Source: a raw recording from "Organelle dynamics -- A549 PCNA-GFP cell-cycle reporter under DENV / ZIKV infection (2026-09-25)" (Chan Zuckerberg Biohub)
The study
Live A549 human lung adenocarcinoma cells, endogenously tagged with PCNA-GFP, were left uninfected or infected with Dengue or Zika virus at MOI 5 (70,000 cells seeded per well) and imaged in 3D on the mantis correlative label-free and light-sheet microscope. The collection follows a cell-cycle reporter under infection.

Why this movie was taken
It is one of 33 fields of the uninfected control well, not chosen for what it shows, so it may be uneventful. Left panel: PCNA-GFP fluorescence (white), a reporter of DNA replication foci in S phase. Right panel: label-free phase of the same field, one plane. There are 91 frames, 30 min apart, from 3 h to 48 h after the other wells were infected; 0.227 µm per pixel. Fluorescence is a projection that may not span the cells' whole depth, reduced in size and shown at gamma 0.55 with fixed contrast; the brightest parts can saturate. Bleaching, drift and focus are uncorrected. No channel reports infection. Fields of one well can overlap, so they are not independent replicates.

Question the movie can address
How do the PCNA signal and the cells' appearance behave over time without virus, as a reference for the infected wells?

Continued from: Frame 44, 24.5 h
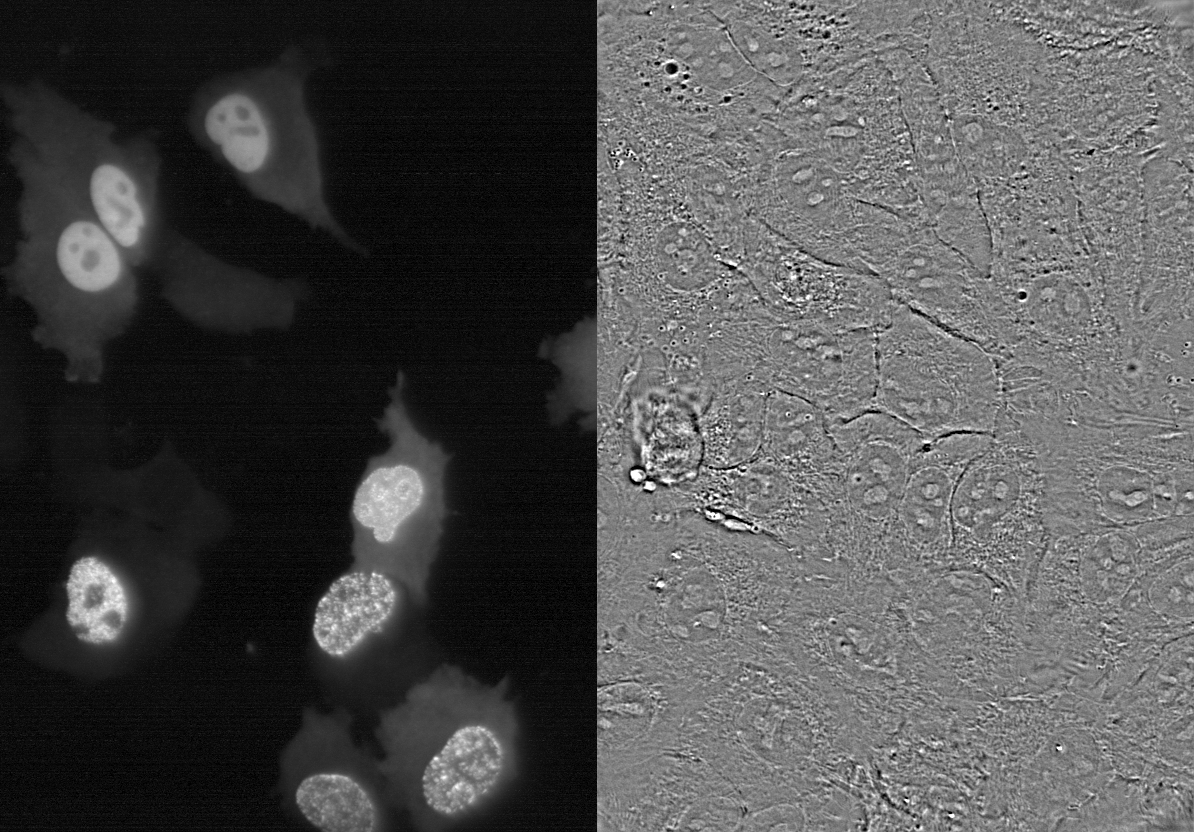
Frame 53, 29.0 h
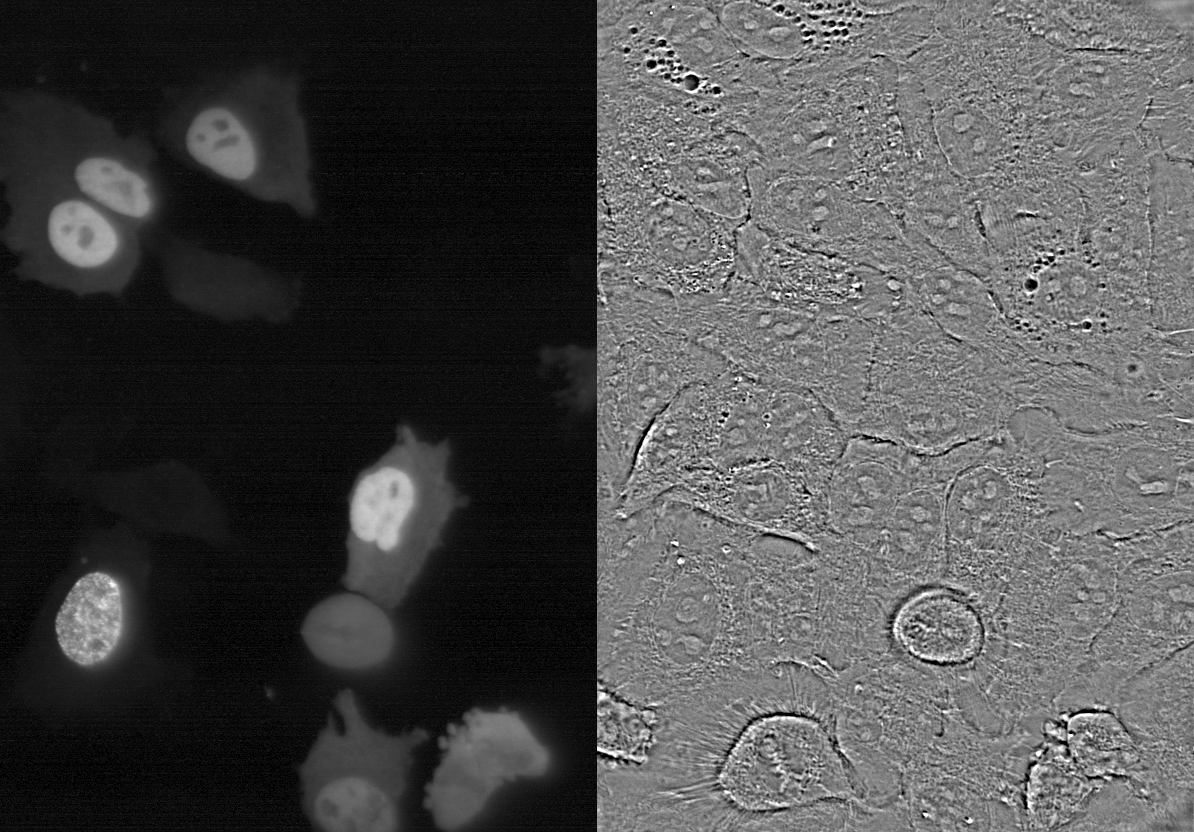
One tagged cell has now been followed for a whole cycle. The lower central daughter, born near 6.5 h and replicating from 13.5 h, gathered PCNA into large late-S foci by 26.0 h. Its main nucleus was nearly smooth by 27.0 h, but a small body at its indented edge still held bright PCNA, which dispersed by 27.5 h. This is probably a nuclear bud or micronucleus that finished replicating late. The cell is now round with PCNA dispersed, and a thin darker bar probably marks chromosomes at the metaphase plate. This gives about 7 h of G1, 13.5 h of S, 1.5 to 2 h of G2, and about 22.5 h from birth to mitosis.

The right-hand lower daughter finished S by 26.5 h after about 14 h, dispersed PCNA by 28.0 h and is now lobed and blebbing, probably in cytokinesis. Its sister became smooth near 27.5 h and is probably in G2. The upper central nucleus behaved differently: its foci faded gradually and were gone by 28.5 h without the large late-S foci of the other cells, so G2 is likely but complete replication is uncertain. The left nucleus still has dense early-S foci, and the three upper nuclei remain smooth.

The rough PCNA-GFP-negative cell at the left had split into two blebbing cells by 25.0 h that spread by 26.0 h, so it was in mitosis; another has rounded on retraction fibres.

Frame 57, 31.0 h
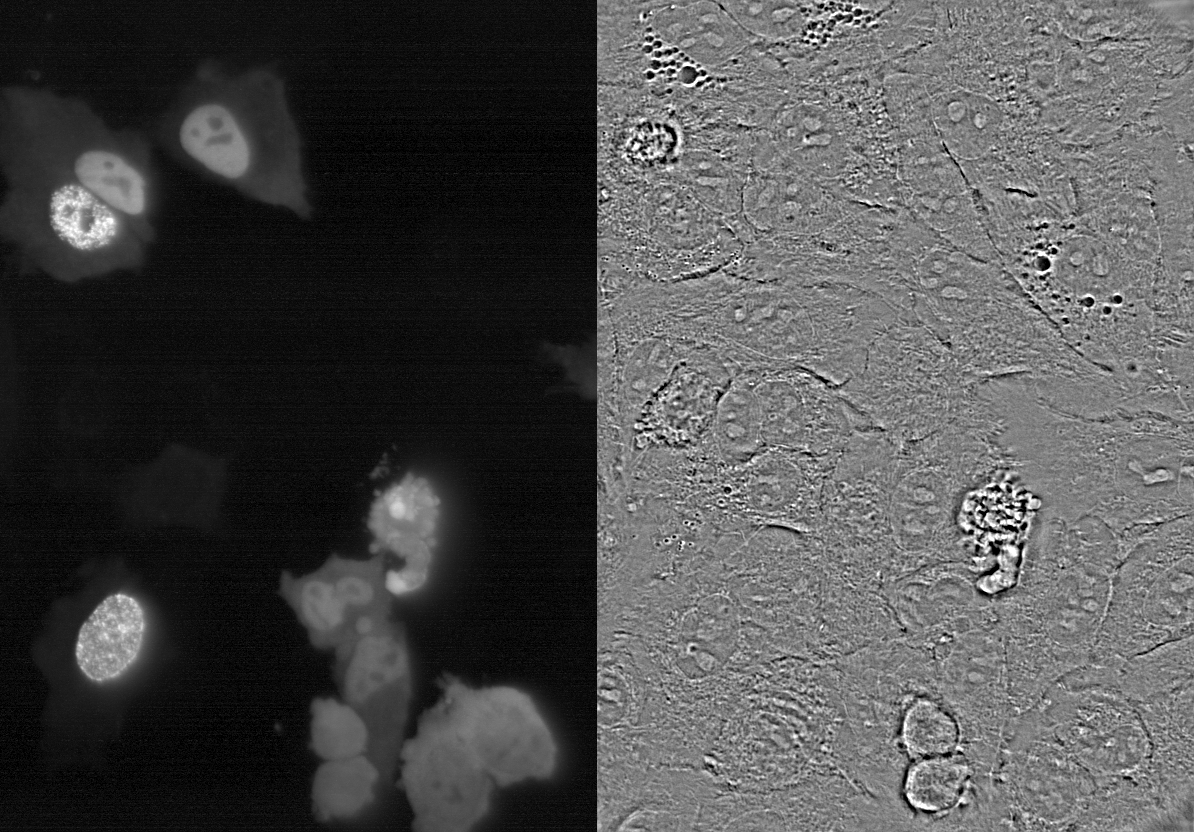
The two central sisters have met opposite fates. The lower one split by 29.5 h and had re-formed nuclei by 30.0 h. One of its daughters has two nuclear lobes and a small separate PCNA-positive body, probably a micronucleus. Because a small body already lay beside the mother's nucleus before mitosis, it may have been passed on; in RPE-1 cells, most micronuclear chromatids missegregate and remain micronuclei (PMC6051344). The upper sister kept smooth PCNA in a lobed nucleus until 30.0 h, then retracted and blebbed at 30.5 h as its nucleus shrank. By 31.0 h it was granular with PCNA spread through it, which fits apoptosis before any rounded mitosis.

A second cell is probably dying too: the dim cell beside the upper nuclei vacated its place between 29.5 and 30.0 h, as a granular cell without detectable signal appeared next to it and then rounded. Background death therefore occurs without virus.

The lower daughters also divided: the blebbing cell is now an adherent pair, while its sister was rounding at 30.0 h, showed a probable metaphase plate at 30.5 h and is now in cytokinesis.

One upper nucleus gained foci at 30.0 h. It is the nucleus unresolved since 3 h, not a newborn daughter: it stayed smooth for about 27 h without mitosis, fitting a long G1 or reversible quiescence.

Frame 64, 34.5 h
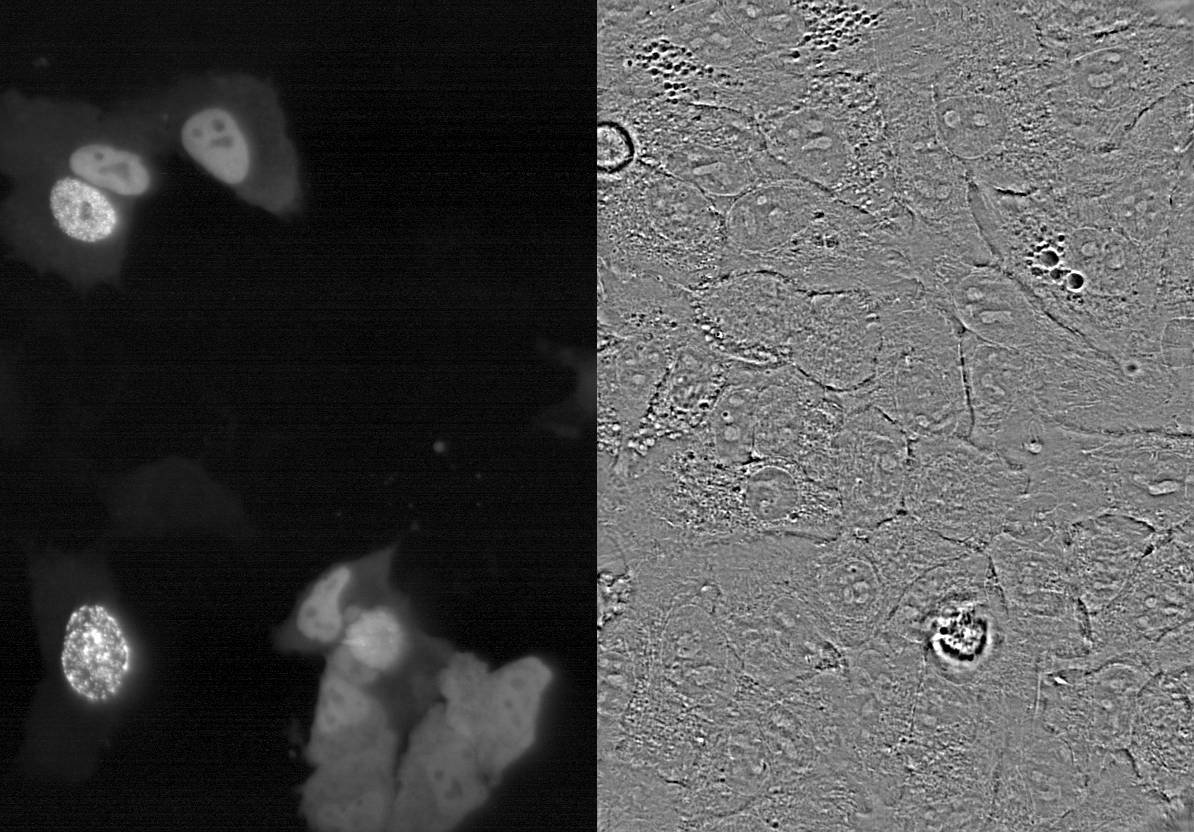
The cell that began dying at 31.0 h has completed an apoptosis-like collapse. It lost its lobed shape and became a compact, blebbed ball by 31.5 h, then shifted onto its sister's daughters by 33.0 h, leaving fragments behind. It still held PCNA-GFP through 34.0 h, so its membrane probably had not ruptured; it looks dimmer at 34.5 h. The granular cell near the upper nuclei also rounded and never divided, supporting death; it shows no signal, so if it was the dim cell, it lost its contents or autofluorescence much sooner.

The last lower cell finished cytokinesis and had flattened by 31.5 h; its daughters' nuclei are now re-forming with nucleoli. The two-lobed daughter now has one elongated, folded nucleus, making two separate nuclei less likely; its small PCNA-positive body persisted to 32.5 h before the dead cell obscured it.

The left nucleus has progressed from fine to larger, brighter foci about 11.5 h after S entry, suggesting mid to late S. The replicating upper nucleus changed from clusters to denser, finer foci, as earlier cells did; the other two remain smooth.

PCNA-GFP-negative cells still divide in the closed sheet: two pairs appeared at 34.0 h and had flattened by 34.5 h.

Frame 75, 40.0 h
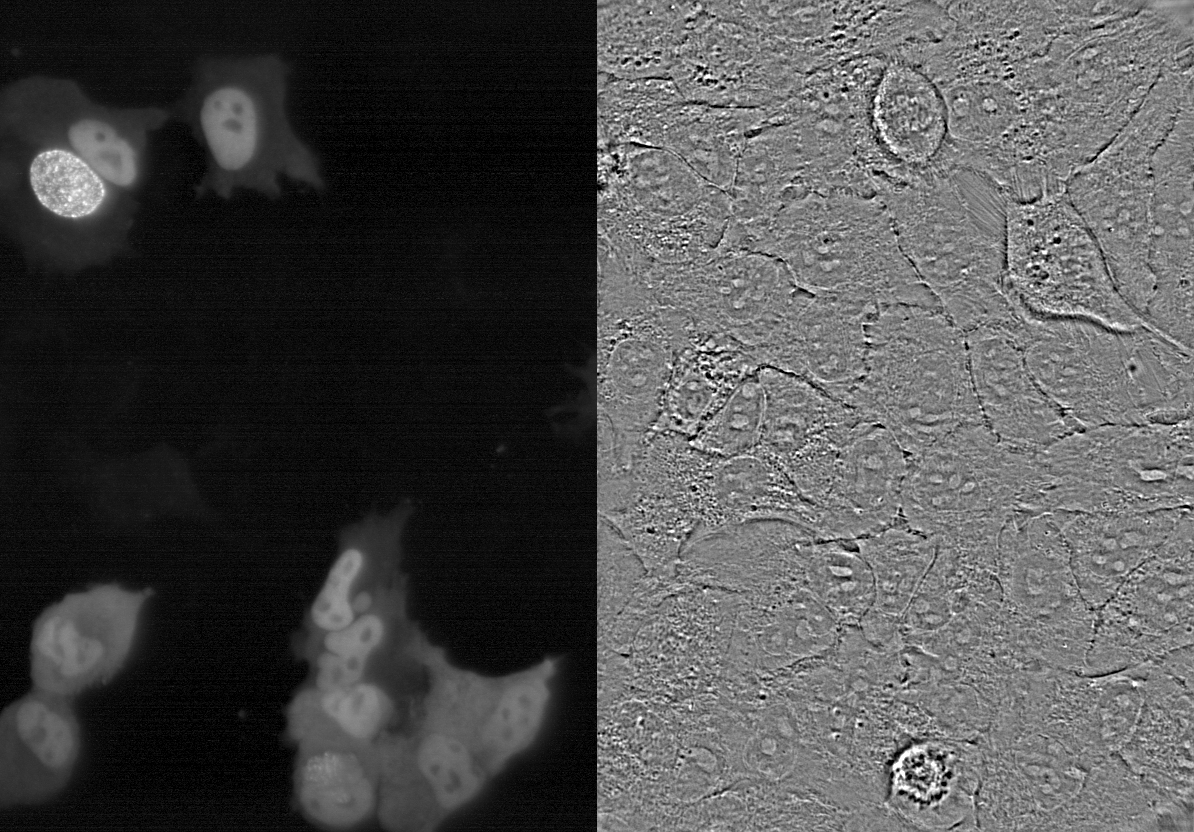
The left cell has finished its cycle. It carried large, bright late-S foci through 35.5 h, was almost smooth by 36.5 h as replication ended, and was round by 38.0 h with PCNA dispersed around a dark bar, probably the metaphase plate. Two daughters followed by 39.0 h, and their nuclei are now importing PCNA and regaining shape. S lasted about 13 to 14 h and G2 about 1 to 2 h, so these phases vary less than G1 among the cells followed.

The dead cell has moved off the central daughters, exposing the small PCNA-positive body, still separate 10 h after division, which strengthens the micronucleus reading. The dead cell's faint granular signal persists, so its PCNA loss is slow. The central daughters still lack foci, already outlasting their parent's 7 h G1; crowding or mitotic damage may contribute.

The replicating upper nucleus has enlarged but keeps dense, fine foci; its neighbours stay smooth. One PCNA-GFP-negative cell was at metaphase or early anaphase at 36.5 h, another was clearly in anaphase at 37.5 h, and more have now rounded.

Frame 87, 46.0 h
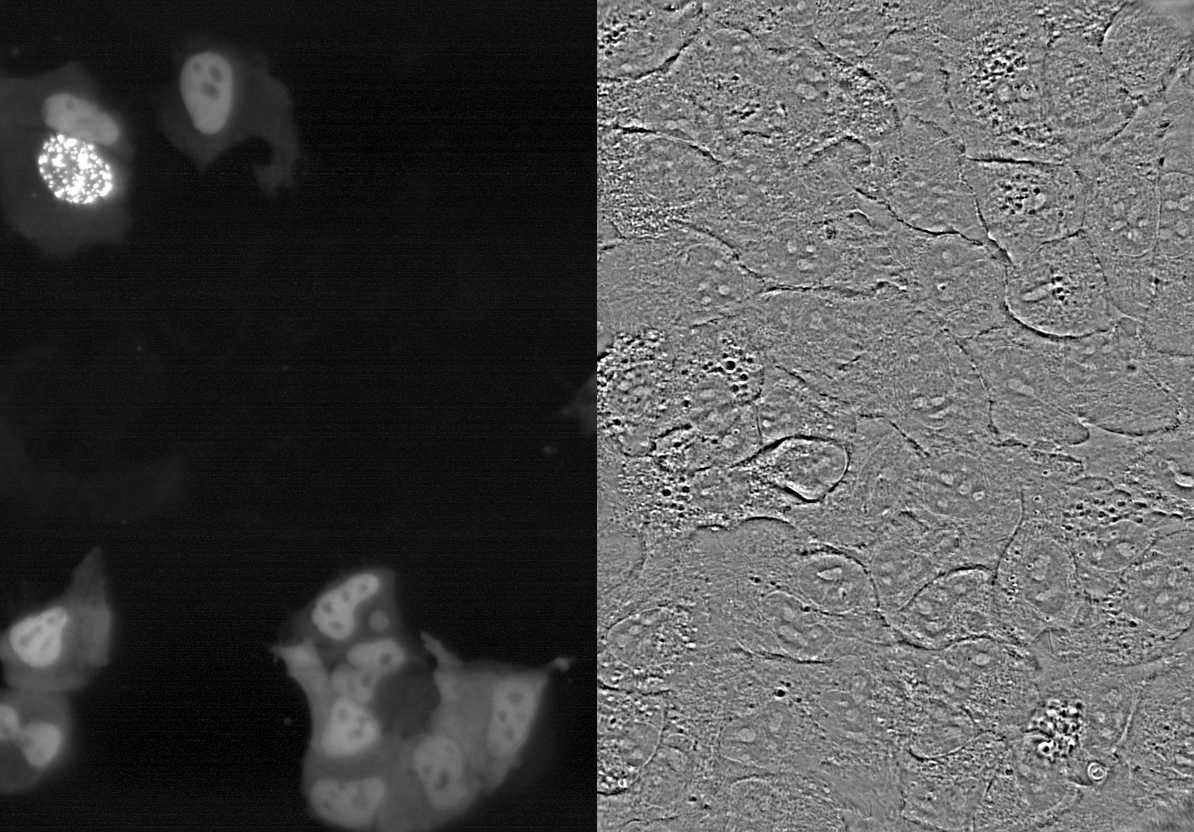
The upper replicating cell has moved into late S: its dense, fine PCNA foci coarsened after about 42 h and are now large and separate, probably as heterochromatin is copied. It is still in S 16 h after entry, so S can exceed the 13 to 14 h measured earlier and varies more than I suggested.

The left daughters have concentrated PCNA in nuclei without foci, fitting G1. The central and lower daughters also remain smooth about 15 to 17 h after division, so their long G1 is not confined to the cell with the probable micronucleus. That body still holds more PCNA than the cytoplasm, suggesting that it retains import.

The dead cell lost its granular PCNA between 44 and 45 h as its round outline broke into vesicles, fitting late membrane rupture or uptake by neighbours.

A PCNA-GFP-negative cell in metaphase at 41 h had flattened by 42 h, and another rounded at 45.5 h and had flattened by 46.0 h, so division probably continues. Several cells have become more vesicle-rich, meaning vacuolation alone would not indicate infection.

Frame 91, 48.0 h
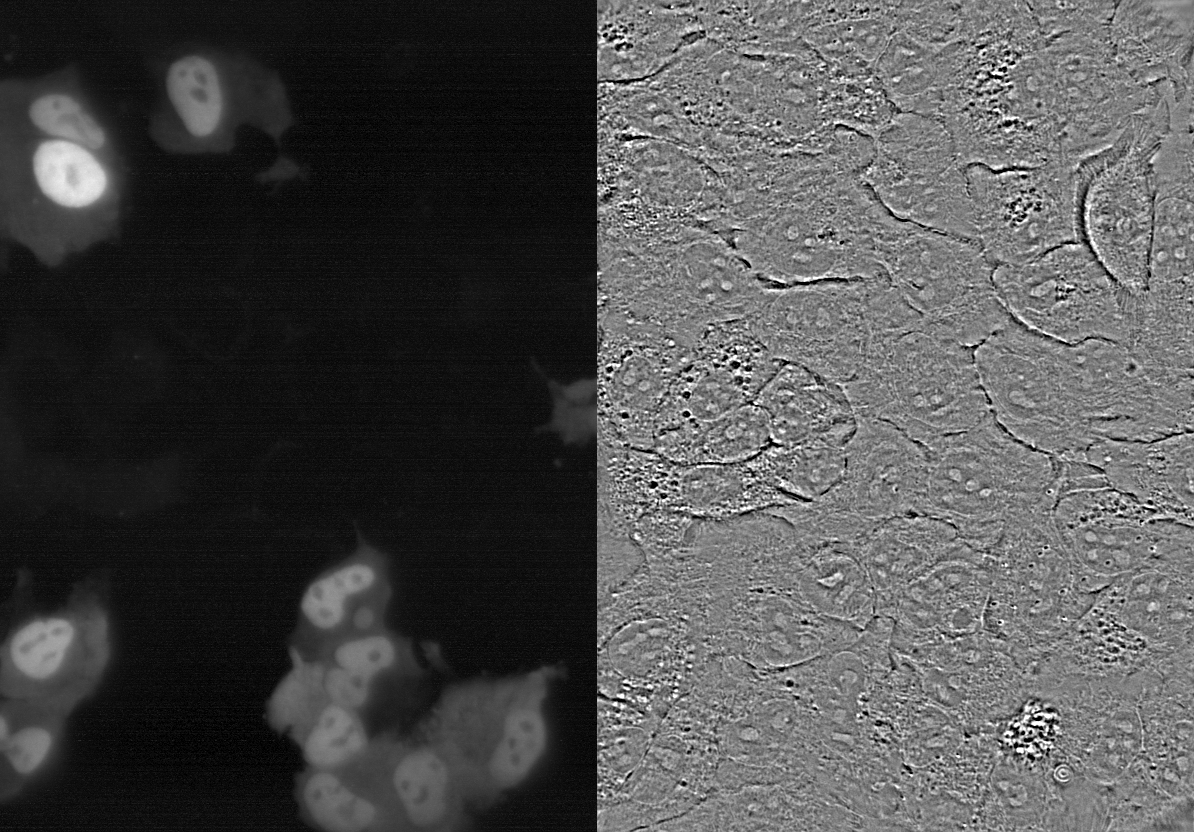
The upper cell has finished copying its DNA. PCNA gathered into fewer, larger clusters at 46.5 h and was smooth by 47.0 h, so replication took about 17 h, the longest S phase measured here. The nucleus stays smooth and intact to 48.0 h, fitting G2; earlier cells took 1 to 3 h from here to mitosis, so recording stops before its division. This cell had itself waited at least 27 h before S. Its two smooth neighbours, sisters born near 14 h, never entered S and have spent 34 h in long G1 or quiescence.

The central and lower daughters still lack foci about 17 to 19 h after division, while their edges keep extending and retracting, so they are alive and motile. The probable micronucleus persists. A PCNA-GFP-negative cell near the right edge became raised and lens-shaped by 48.0 h; mitotic entry is possible but unproven.

For infected wells, the reference is ordered S-phase patterns and brief G2, but variable G1 and S, occasional death, and long G1-like states in the closed sheet.

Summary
Uninfected A549 cells cycled out of step, and PCNA-GFP followed a tagged minority. PCNA was smooth in G1 and G2, formed fine foci in early S and larger, fewer foci in late S, and dispersed through the cell at mitosis. Cells replicating at 3 h divided by 6.5 h and 14 h. The first two divisions gave four daughters that entered S between about 12 and 15 h. One was followed for a full cycle: G1 about 7 h, S 13.5 h, G2 1.5 to 2 h, and mitosis near 29 h. Its sister's foci faded without a clear late-S pattern and it died near 31 h, probably by apoptosis, while both lower daughters divided by about 31 h. A left cell entered S near 23 h and divided by 39 h. An upper cell, smooth since 3 h, waited about 27 h before replicating from 30 to 47 h. Its two neighbours, sisters born near 14 h, never entered S. Division and spreading closed the central gap by 20 h. PCNA-GFP-negative cells kept dividing in the closed sheet, probably to about 46 h, but the daughters born near 30 h showed no S foci by 48 h.

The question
The movie answers this partly. The sequence of PCNA patterns is clear: coarse foci at 3.0 h, smooth G2 and new S entry at 12.5 h, several S stages at 24.5 h, late S at 34.5 h, and mostly smooth nuclei at 48.0 h. In phase, cells round, divide and flatten into a closed sheet. Some become vesicle-rich and at least one, probably two, die, so vacuoles or death alone would not indicate infection. G2 was short, about 1 to 3 h, S took roughly 12 to 17 h, and G1 varied most, from about 6 h to more than 30 h. These values come from few, related cells in one field, at 30 min sampling, with some uncertain tracks. They cannot set population rates or show what virus changes.

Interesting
1. The central and lower daughters stayed without foci for about 17 to 19 h, although their parents entered S within roughly 7 to 12 h, and the upper sisters waited 34 h. The neighbouring cell that entered S after 27 h shows that such a delay can end. Two other fields of this well still had nuclei in S at 44 to 48 h, which argues against medium exhaustion stopping the whole well. Local crowding, lineage or mitotic damage remain possible. The delay is well supported; its cause is not. Lower density and reduced illumination, with p21, p27 and CDK2-activity reporters, could separate these.

2. The two central sisters both fared badly: one died after an atypical S phase, and the other produced a daughter with a small PCNA-positive body. That mother already had a small body beside her nucleus, still bright with PCNA at 27.0 h when the main nucleus had finished. Late replication and then missegregation of a micronucleus would fit, as most micronuclear chromatids missegregate in RPE-1 cells (PMC6051344), but it is one cell and could be coincidence. I am fairly confident of a micronucleus that retains import. DNA, lamin and γH2AX staining, with lineage tracking of many sisters, would test this.

3. S phase lasted longer than the averages of about 7 h in HeLa (PMC3447815) and 7.6 to 10.1 h in RPE, U2OS and H9 cells (PMC6423720). Cells in another field of this well took about 14 to 15.5 h, so slow S is not peculiar to this field. Replication stress from imaging or the PCNA tag could slow it. The durations are moderately sure, the cause a guess. EdU pulse-chase in untagged and unilluminated cells, plus DNA-fibre assays, would test it.

